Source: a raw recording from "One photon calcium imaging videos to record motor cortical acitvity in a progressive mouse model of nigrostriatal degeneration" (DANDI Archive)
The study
The authors image primary motor cortex (M1) repeatedly, at several ages, in freely moving MitoPark mice, which gradually lose nigrostriatal dopamine neurons, and in control mice during a reach-to-grasp task. They ask how cortical activity and skilled movement relate to declining striatal dopamine.

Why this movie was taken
It is one of many sessions in the collection, not chosen for what it shows. It is a control (non-parkinsonian) mouse, ncb1796, at the 16-week age point. Excitatory neurons in M1, listed as layer 5 intratelencephalic (IT) cells, carry viral CaMKII-GCaMP6f (brighter when calcium rises as a neuron fires). They are seen from the side through a prism GRIN lens with a head-mounted one-photon microscope. Left panel: fluorescence with out-of-focus glow; any blood vessels look dark. Right panel: same field, local dF/F minus its 25 px blur, zeroed at each pixel's 25th percentile, -0.3% (black) to +4.3% (white); field-wide changes are removed, and vessel edges may show with motion or width changes. Recorded at 20 Hz; 7 raw frames averaged per frame (about 0.35 s), 171 frames, 0 to 59.45 s, from the middle of a longer session. No motion or bleaching correction. Scale and reach times are not given; the view may be rotated or mirrored.

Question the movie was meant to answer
Which places in the field change in calcium signal during the minute, when, and do any change together or repeatedly?

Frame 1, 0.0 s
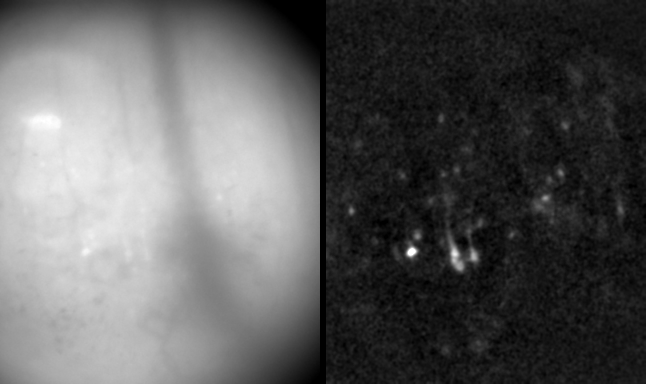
Motor cortex pyramidal neurons collect input along an apical dendrite that climbs toward the pial surface, and those of the layer 5 IT class send their output to other cortex and striatum, where dopamine from the midbrain modulates the circuit. When such a neuron fires, voltage-gated channels admit calcium, which GCaMP6f reports. The indicator rises within tens to hundreds of milliseconds of a burst and decays more slowly, so each 0.35 s frame summarises recent firing rather than single spikes. This control mouse should have intact dopamine input, and the minute will show which cells fire, and whether they do so together or repeatedly.

A sparse subset is already active. One compact soma is far above its own quiet level, and nearby a few neurons glow in both soma and a tapering process, probably the apical dendrite, which suggests calcium has risen in the dendrite too, perhaps through back-propagating spikes. These processes run roughly parallel to the large dark vessel, probably a penetrating one, so the pia likely lies in the direction they point. Across the vessel, a small cluster is weakly active. The brightest patch in raw fluorescence has no dF/F counterpart here, so its brightness is resting fluorescence rather than firing at this moment. One frame cannot show whether these cells started together.

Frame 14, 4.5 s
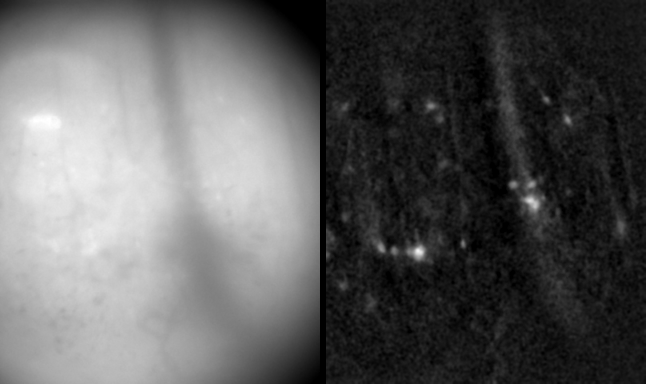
Firing passes among different small sets of neurons, rather than one ensemble staying on. The two neurons with glowing apical dendrites dim sharply within 0.7 s and are almost silent by about 2 s, as GCaMP6f would report once a short burst ends and calcium is pumped out. A neuron beside the brightest soma joins it. Both then decline, before another immediate neighbour fires at 3.5–3.8 s with a short process above it, and a fourth in the row appears by 4.5 s. Their somata stay in place, so these are separate cells firing in staggered order; one pass cannot show that the sequence is wired.

At 0.7 s calcium jumps in several distant places at once: the row neighbour, a soma at the field edge, and a compact cell beyond the vessel. Also beyond the vessel, a long process lights up, with a diffuse glow at its pial end and a spot below its deep end. This is probably an apical dendrite with its tuft and perhaps its soma, though ownership is unproven. Shared input could explain the coincidence. All have weakened by about 3 s. By 4.5 s several somata along the vessel have risen together.

The vessel brightens as a diffuse band from about 2 s while the tissue shifts sideways by a small fraction of a soma width, so this is mainly displacement, not firing.

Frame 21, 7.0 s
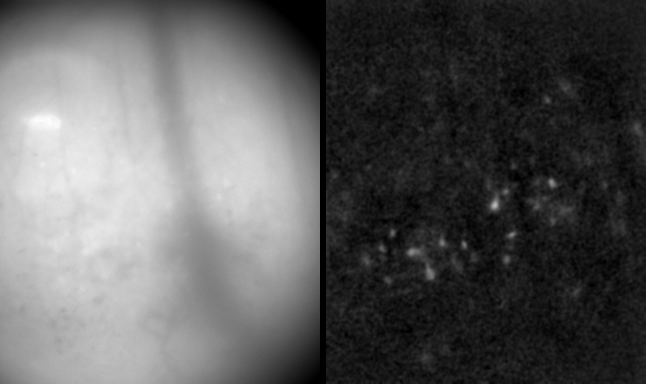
Firing keeps passing between neighbouring neurons. At 4.9 s the neuron at the far end of the row flares, while the soma that led at 4.5 s fades. The cell just above it follows, peaking around 5.6 s as the first declines. Another soma farther along brightens too. The long thin line above it is probably a vessel edge rather than its dendrite, because the line appears while the tissue is shifted sideways and is gone by 6.3 s, when the soma is still active. The cluster by the vessel fires together at 4.5–5.6 s. Its brightest member halves in about 1 s, no slower than the row cells, so one short burst each could explain it, although a companion fades more slowly.

Between 5.6 and 6.3 s the active set broadens: somata appear on both sides of the vessel, and by 7.0 s many modest cells replace the few strong ones, including a new one below the row. The vessel band and most fine parallel streaks vanish over the same gap as the tissue returns, so movement or a slight focus change may contribute to this apparent co-onset. The whole displacement is only a fraction of a soma width, so the row somata stay identifiable.

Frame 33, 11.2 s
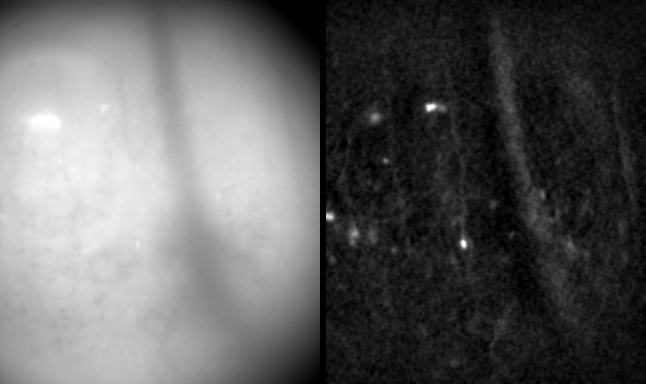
Activity in this patch of motor cortex first spreads across many neurons, then narrows to a few strongly firing ones. By 8.4 s, the modest cells of the lower row have given way to scattered somata closer to the presumed pia. One soma, weakly elevated at 7.0 s, flares by 8.4 s, falls to about half by 10.1 s and returns to full brightness by 10.8–11.2 s, while most companions have faded by 9.8 s. The second climb shows that it fired a new burst, rather than clearing calcium slowly. The diffuse patch across the vessel outlasts many of them, then weakens. At 10.5 s a compact source nearer the pia switches on, and a dimmer neighbour joins it by 10.8–11.2 s; they are probably superficial cells or bright dendrite segments.

The vessel band returns strongly at 11.2 s, along with fine parallel streaks, as the tissue shifts sideways. One streak reaches the persistent soma, but it was absent at 10.8 s when that soma was just as bright, so it is probably a vessel edge and not the apical dendrite. The bright raw patch now shows a modest local rise from about 10 s, either activity or slight movement.

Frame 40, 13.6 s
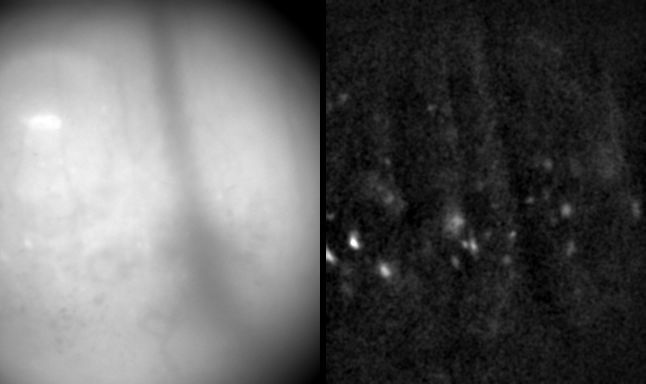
The lead in firing moves from the sources near the presumed pia to neurons at the level of the row, again as staggered, partly overlapping events. The superficial pair weakens by 11.9 s and is nearly silent by 13.6 s. Meanwhile an elongated neighbour beside the persistent soma appears at 11.5 s, and two cells beyond the vessel strengthen by 11.9 s, perhaps sharing input. Between 11.9 and 12.6 s, a second soma flares directly against the persistent one, while a row soma and a cell at the field edge become strong. The adjacent pair then declines as another neuron below the row rises from 12.9 s. A blurred glow growing above the pair is probably an out-of-focus cell.

The vessel band and fine streaks fade at 11.5 s, return, then largely vanish between 13.3 and 13.6 s, exactly as the tissue shifts sideways and back, while several somata stay bright throughout. The streaks are therefore mainly vessel edges, and the somata's light is calcium.

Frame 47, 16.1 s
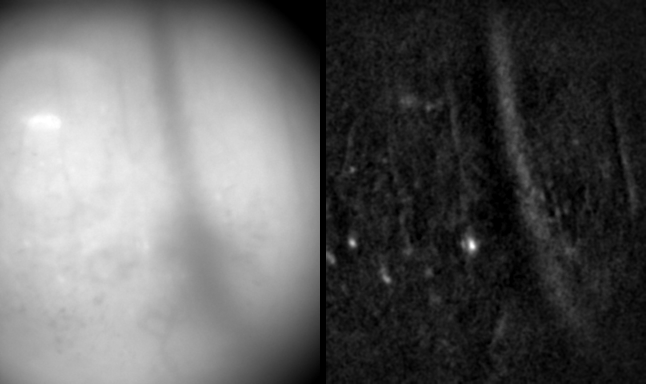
Activity contracts from a scattered group to a few neurons, and one of these fires again. The adjacent pair below the blurred glow stays dim until 14.3 s. One member then climbs through 14.7 and 15.4 s and is the strongest cell at 15.7–16.1 s, while its partner stays much weaker. This second rise at a fixed site means renewed firing, not slow decay, and shows that touching somata need not fire equally. Meanwhile the blurred glow fades away, the cells beyond the vessel subside, and the bright row soma declines gradually.

Nearer the presumed pia, a compact source rises from 14.0 s and peaks around 14.3–14.7 s, with a weaker one below it at 14.7 s. It probably repeats the 10.5 s superficial event. Its elongated form would suit a dendrite segment or two close cells.

The vessel band flickers, weak at 15.7 s and strong with fine streaks at 16.1 s. The pair member was already bright while the band was weak, so its rise is neuronal; the slight recovery below the row at 16.1 s is less certain.

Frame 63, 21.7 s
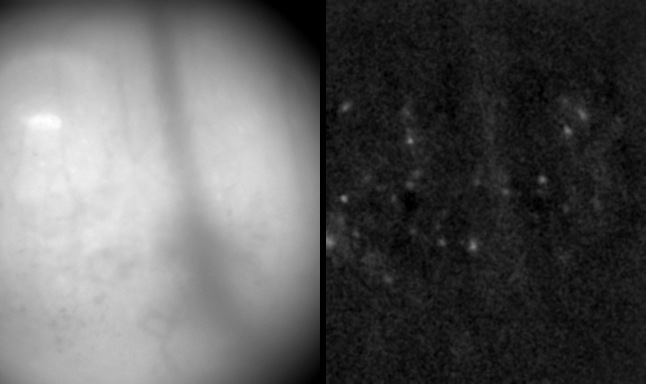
Repeated firing at fixed sites continues, and calcium events arise on both sides of the vessel. The strong member of the touching pair decays to 17.8 s, just as its next neighbour in the row flares with a short process toward the presumed pia, probably proximal apical dendrite. By 18.9 s the neighbour has dropped and the first soma has fired again: it climbs by about two thirds within 0.7 s, peaks at 19.2 s above its earlier maximum, and has nearly fallen back to its 17.8 s level by 20.6 s. That rise is far larger than the small tissue shift at the time could produce. A cell below the row behaves similarly: bright with companions at 17.1 s, nearly silent at 18.9 s, up again at 19.9 s.

Beyond the vessel, a soma that was strong at 11.9 s fires again at 18.2–18.9 s. Nearer the pia, a compact edge source joins by 18.9 s and fades over about 2 s, with dimmer companions. By 21.7 s the row is weak, while several cells beyond the vessel, not evident at 20.6 s, have appeared together with little vessel band. Shared input is plausible, but a single coincidence cannot establish it.

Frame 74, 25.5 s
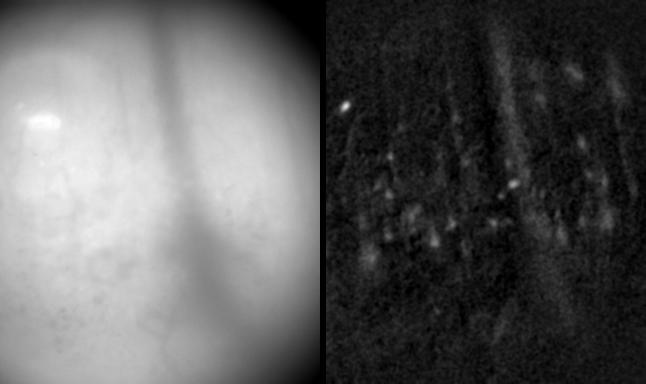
One neuron or dendrite near the presumed pia now dominates, firing far more strongly than its surroundings. The compact edge source, faint at 21.7 s, climbs steeply by 23.1 s and stays near the top of the dF/F range through 24.1 s before declining by 25.5 s. It is probably the source active at 18.9 s, now in a larger event bright enough to see in raw fluorescence. The plateau suggests sustained or repeated firing.

Meanwhile the group beyond the vessel fades within 0.7 s, as after a short burst, and a cell deeper on that side takes over. A row soma rises at 23.1 s and holds until 24.8 s. Both it and the edge source stay bright at 24.1 s when the vessel band vanishes, so they are neuronal. Between 24.1 and 24.8 s, a soma beside the vessel fires abruptly with a weaker neighbour, perhaps through shared input.

Many modest sources, several of them beyond the vessel, are already active by 24.8–25.2 s, before the tissue shift that brings the streaks and band back at 25.5 s. Much of this broad recruitment is therefore probably real firing, although movement may add to its last frame.

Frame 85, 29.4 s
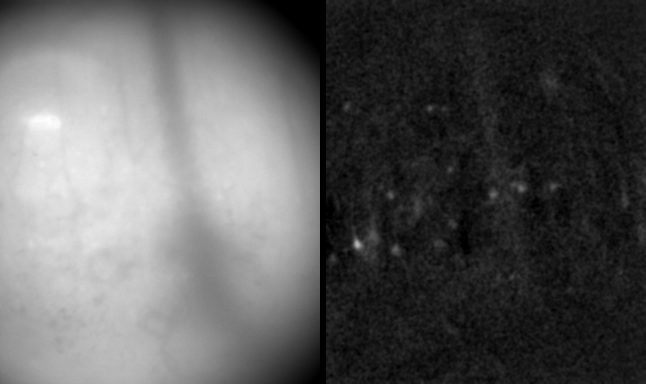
A small set of neurons fires almost together, then falls quiet over about three seconds while a different cell takes over. Between 25.5 and 26.2 s, the two touching sources near the presumed pia that fired at 11 s flare again from near silence, as three somata at the level of the row brighten sharply. Shared input could explain this near-synchrony. The superficial pair keeps its unequal brightness and fades in step through 29.4 s. Because the brighter one fired at 14.7 s while its partner stayed dim, they are more likely two cells, or branches of two cells, that often share input than two parts of one dendrite. The row somata recover at different rates: the middle one drops most by 26.9 s, while its companions linger.

A soma beside the vessel follows from 26.9 s and outlasts them. By 28.7 s a neuron below the row, far from the vessel, fires with a thin process toward the pia, probably its apical dendrite, and it stays clear at 29.4 s as the others dim.

The diffuse sources beyond the vessel fade by 26.9 s at the pace expected after single bursts, while the tissue is still partly shifted, so their fading does not show that they were movement. The faint streaks remain unreliable.

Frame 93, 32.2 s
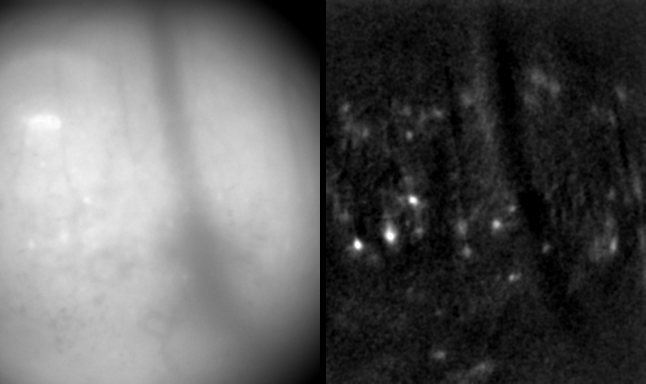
Firing spreads through neighbouring neurons in staggered order until three are strongly active together. The soma below the row that led at 29.4 s drops by 30.4 s, then fires again from 31.1 s and surpasses its earlier level. Its neighbour rises at 30.4 s and becomes very bright by 31.1 s, with a tapering process toward the presumed pia, probably calcium in the proximal apical dendrite. A third, nearer the pia, appears faintly at 31.1 s and peaks at 32.2 s. All three now show in raw fluorescence, and their sustained brightness suggests continued bursts. Shared excitation or local recurrent input could produce this overlap.

Beside the vessel, one soma leads at 30.4 s, then weakens as its neighbour takes over by 31.8 s; a deeper touching pair peaks near 31.1 s.

From 31.1 s the vessel's far edge darkens while its near side brightens, favouring sideways displacement over simple dilation. The many modest sources appearing by 32.2 s may therefore partly reflect movement.

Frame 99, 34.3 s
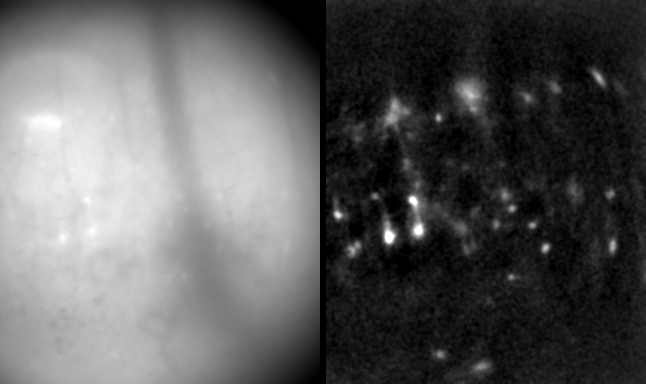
Activity widens across the cortex, with more places active than at any earlier moment, and calcium appears in what looks like a whole apical arbor. The soma farthest from the vessel declines to about half its peak by 34.3 s, but the other two of the trio stay near their maximum. A soma below the superficial member starts rising at 32.2 s and steps up again at 33.6 s to match them. At 33.9 s a thin, beaded process becomes traceable from this vertically aligned pair toward the presumed pia, and the branching glow at its end is brightest at 34.3 s. This is probably an apical dendrite and tuft, though which soma owns it is unclear. The arbor lights almost 2 s after the lower soma's first rise but within one or two frames of its second, as if only a stronger burst engaged the tuft. In visual cortex, many somatic events fail to reach the tuft, and fast bursts or strong tuft input couple the two (PMC6974354). Other cells' processes could contribute.

A second diffuse glow beside the vessel grows steadily from 32.9 s, possibly another tuft. As the vessel's dark edge fades by 34.3 s, both glows persist, which argues against movement. Across the vessel, an elongated superficial source joins from 33.2 s, suggesting broader recruitment near the pia.

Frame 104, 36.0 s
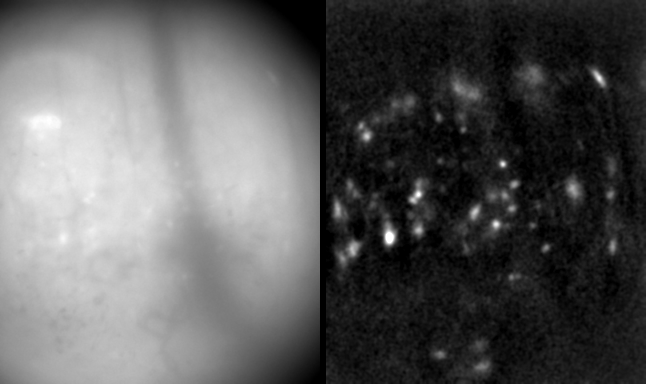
The apical arbor event ends while firing spreads to a cluster beside the vessel. The beaded process is mostly lost by 35.0 s, and its tuft breaks into a faint, broad glow by 35.7 s. The lower soma of the aligned pair declines more gradually. Thin dendrites often clear calcium faster than somata, so this fits one cell's arbor, but the upper member dims too and ownership stays unresolved. As that upper source fades, one touching it takes over from 35.3 s. The row soma beside them stays near maximum, suggesting continued bursts.

Several compact sources next to and overlying the vessel strengthen from 34.6 to 35.3 s, and an elongated neighbour follows. Without a vessel band, movement is an unlikely cause, and shared input is plausible.

Nearer the presumed pia, one source leads from 34.6 s before its touching neighbour overtakes it by 35.7 s. The glow by the vessel fades slowly as another spreads across it, probably a second set of tufts.

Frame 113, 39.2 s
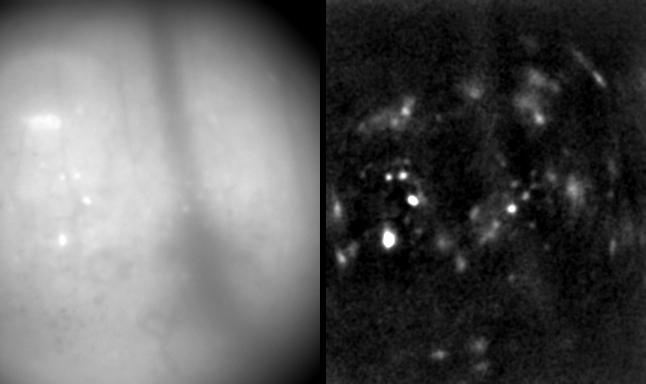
Activity stays widespread, but the brightest calcium concentrates in a few row-level neurons, while the cluster beside the vessel narrows to one leading cell. The brightest row soma dips around 37.1–37.8 s, then climbs to its strongest level here by 39.2 s, so new bursts are renewing its calcium. In the touching pair just pia-ward of it, the deeper member overtakes the other by 37.8 s and stays strong. Two small neighbours farther toward the presumed pia emerge together at 38.5 s and are bright by 39.2 s, also in raw fluorescence. Shared input could explain this. Beside the vessel, one soma strengthens from 38.1 s as its companions dim.

Nearer the pia, a compact source flares at 37.1 s within the glow beside the vessel, then fades. Another dominates at 37.8–38.5 s farther from the vessel, at a place beside the probable tuft that was also active from about 32.5 s, before a diffuse glow spreads around it. A site that fires on its own like this could be a superficial cell or a bright apical branch segment, so the tuft interpretation remains uncertain.

The vessel edge darkens at 37.8 s, suggesting movement, but it has largely recovered while the late risers brighten.

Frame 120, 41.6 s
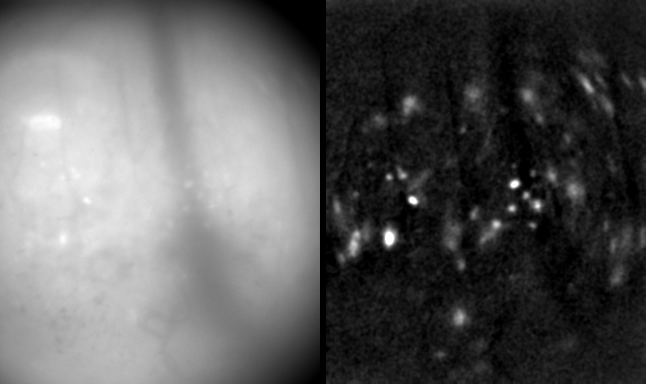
This is the broadest activity so far, as the cluster beside the vessel re-expands from one leading cell into a group of about six, and the lead then passes within it. Companions strengthen from 39.9 s and several are comparably bright by 40.6 s. The most pia-ward of the strong cells then climbs abruptly at 41.3 s and dominates by 41.6 s, while the former leader weakens. Shared input could hold this group active, with each neuron bursting at its own time. The brightest row soma and the deeper pair member stay high, probably through continued firing. Of the two small neighbours above them, the brighter one fades by 40.6 s as an elongated source touching it appears.

Nearer the presumed pia, three glows at similar depth, spread across both sides of the vessel, reach their maxima almost together at 40.2–40.6 s, although they begin at different times, and all dim by 41.6 s. Shared superficial input would suit this, and they could be tufts or out-of-focus superficial cells.

Well below the row, a deeper cell emerges at 40.6 s and rises steadily. Dark vessel lines sharpen from 41.3 s, suggesting slight movement, so weak late streaks are unreliable.

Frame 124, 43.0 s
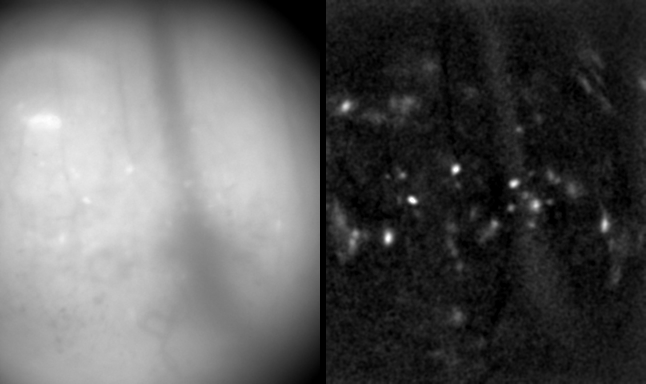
Firing moves to new neurons while the previously dominant group winds down. A compact soma between the row and the vessel emerges faintly at 42.3 s, climbs through 42.7 s and is among the strongest by 43.0 s, also in raw fluorescence. An elongated source beyond the vessel starts in the same interval and is strong by 42.7 s. Shared input could explain this near-coincidence across the vessel, though one pairing cannot show coupling. Near the presumed pia, a third source follows at 42.7 s and strengthens.

The brightest row soma declines gradually, as expected if its bursts become sparser, while the deeper pair member stays high. Most of the vessel cluster and the deep cell weaken, and the superficial glows mostly fade.

Below the row's level, a diffuse glow narrows into a thin process by 42.3 s, then largely disappears. It may be a dendrite clearing calcium, but a vessel edge is possible because vessel contrast also changes. The compact risers were already climbing before the bright vessel band returned at 43.0 s, which favours real firing.

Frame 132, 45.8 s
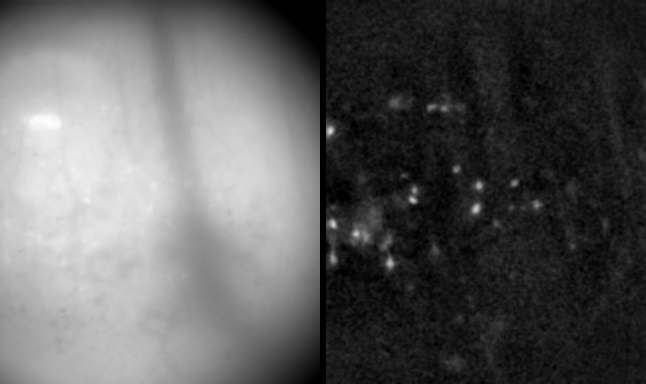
Firing passes from the previous leaders to new sets of neurons, first near the presumed pia, then at row level. Between 43.4 and 44.1 s, the touching superficial pair that fired at 11 and 26 s flares again with a nearby glow. One member then falls to about a third of its peak by 45.5 s and starts rising again at 45.8 s, while its partner fades more slowly without a new rise. They therefore look like two sources that often share input, rather than branches that must fire together.

The row soma fades as a touching companion emerges, while the neighbour farther from the vessel flares by 44.1 s. The deeper pair member slowly declines, but its partner joins from 44.1 s. Two somata nearer the vessel rise in staggered order, the deeper first, and stay bright together from 44.8 s. Renewed bursts could sustain them. A deeper cell below the row fires abruptly at 45.8 s, as a diffuse glow builds around its neighbours, perhaps from out-of-focus cells or dendrites.

Most streaks and the strong vessel band are gone by 44.4 s, yet these somata persist, supporting real firing. The elongated source beyond the vessel fades smoothly from its 42.7 s peak, halving in about 1.4 s like other single bursts, so it too was probably calcium, while another elongated source on that side flares briefly at 43.8–44.1 s.

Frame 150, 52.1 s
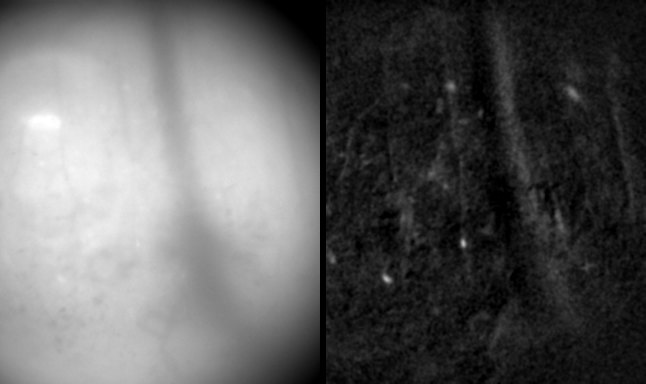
The broad activity subsides over about five seconds, leaving a few neurons firing in turn. By 46.9 s the superficial sources and the glow around the row cells are fading, and the touching pair and two somata nearer the vessel follow by 47.9 s. GCaMP6f would show this as each cell's bursts stop and its calcium is cleared. Two edge somata outlast them, the deeper dominating at 47.9–49.0 s, while a neighbour of the declining deep cell fires briefly. At 48.3 s two well-separated sources pia-ward of the row jump from near silence in the same frame and fade within about 2 s; shared input could do this, but it is one coincidence.

A soma between the row and vessel emerges at 47.9 s, is very bright through 49.0–50.0 s and weakens by 51.1 s. It lies where the persistent soma burst repeatedly at 8–13 s, so this neuron fires again after a long pause. The streak reaching it vanishes while it remains active, so the streak is probably a vessel edge. With little vessel band at 51.1 s, the lull looks real, and one source near the presumed pia flares within it.

By 51.4 s a compact cell below the row, active earlier at 17.1 and 19.9 s, fires strongly again. An elongated source across the vessel peaks by 51.8 s, before the tissue shifts at 52.1 s, so it is probably calcium. The diffuse patches that come with the shift are less certain.

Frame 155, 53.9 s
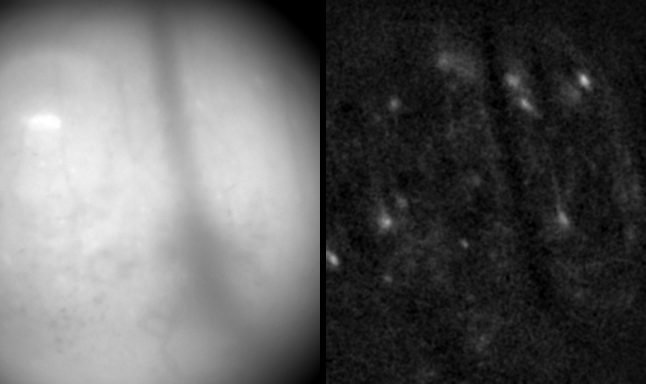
Firing rebuilds after the lull, first near the presumed pia and then in deeper neurons on both sides of the vessel. A compact source beside the vessel flares briefly at 52.5 s, while a soma at the field edge far from the vessel climbs by 52.8 s and stays bright. The two cells strong at 52.1 s decline gradually as their calcium clears.

At 53.2 s a broad superficial glow appears abruptly, probably tufts or out-of-focus cells, then contracts. Across the vessel, two compact sources strengthen by 53.5 s and another joins by 53.9 s. Between 53.5 and 53.9 s, a row soma and a soma beyond the vessel flare together, the latter with a thin process toward the pia, probably its apical dendrite. Shared input could explain this. The superficial lead of about 0.7 s is too long for one dendritic spike travelling to the soma, so it suggests staggered recruitment.

The bright vessel band is gone by 53.2 s, so movement is an unlikely cause of these risers. The elongated source beyond the vessel, which had peaked before the 52.1 s shift, fades gradually through it, as calcium would.

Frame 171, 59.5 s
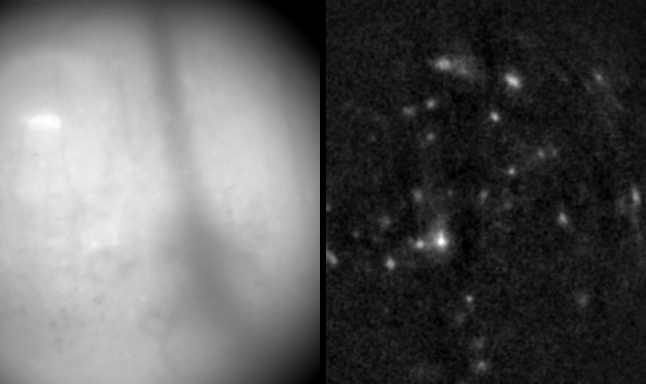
Firing spreads through many small sources, then concentrates into a few strong neurons, several at sites already active. The soma beyond the vessel peaks with its apical process at 54.9 s. By 55.6 s the process has faded while the soma lingers, as expected if the thinner dendrite clears calcium faster. Below the row, a cell appears by 54.9 s, a deeper neighbour leads by 56.7 s and a third, deeper still, outlasts both, which suggests staggered recruitment.

Toward the presumed pia, the compact source that dominated at 38 s flares again at 55.6 s. The touching superficial pair fires once more at 56.0 s, and the edge source of 23 s follows at 56.7 s, when several sources at similar depth are active together, possibly through shared input; they may be small somata or dendrite segments. By 57.7 s the row soma and a superficial source across the vessel, both active at 53.9 s, have recovered from a trough, so they are probably firing again.

A diffuse row-level glow at 58.4 s gives way to a very bright soma at 59.5 s, also visible in raw fluorescence, at the site of the row neuron that flared at 17.8 s. Elongated edge streaks remain uncertain. Across the minute, individual cells recur, but no fixed ensemble order is established.

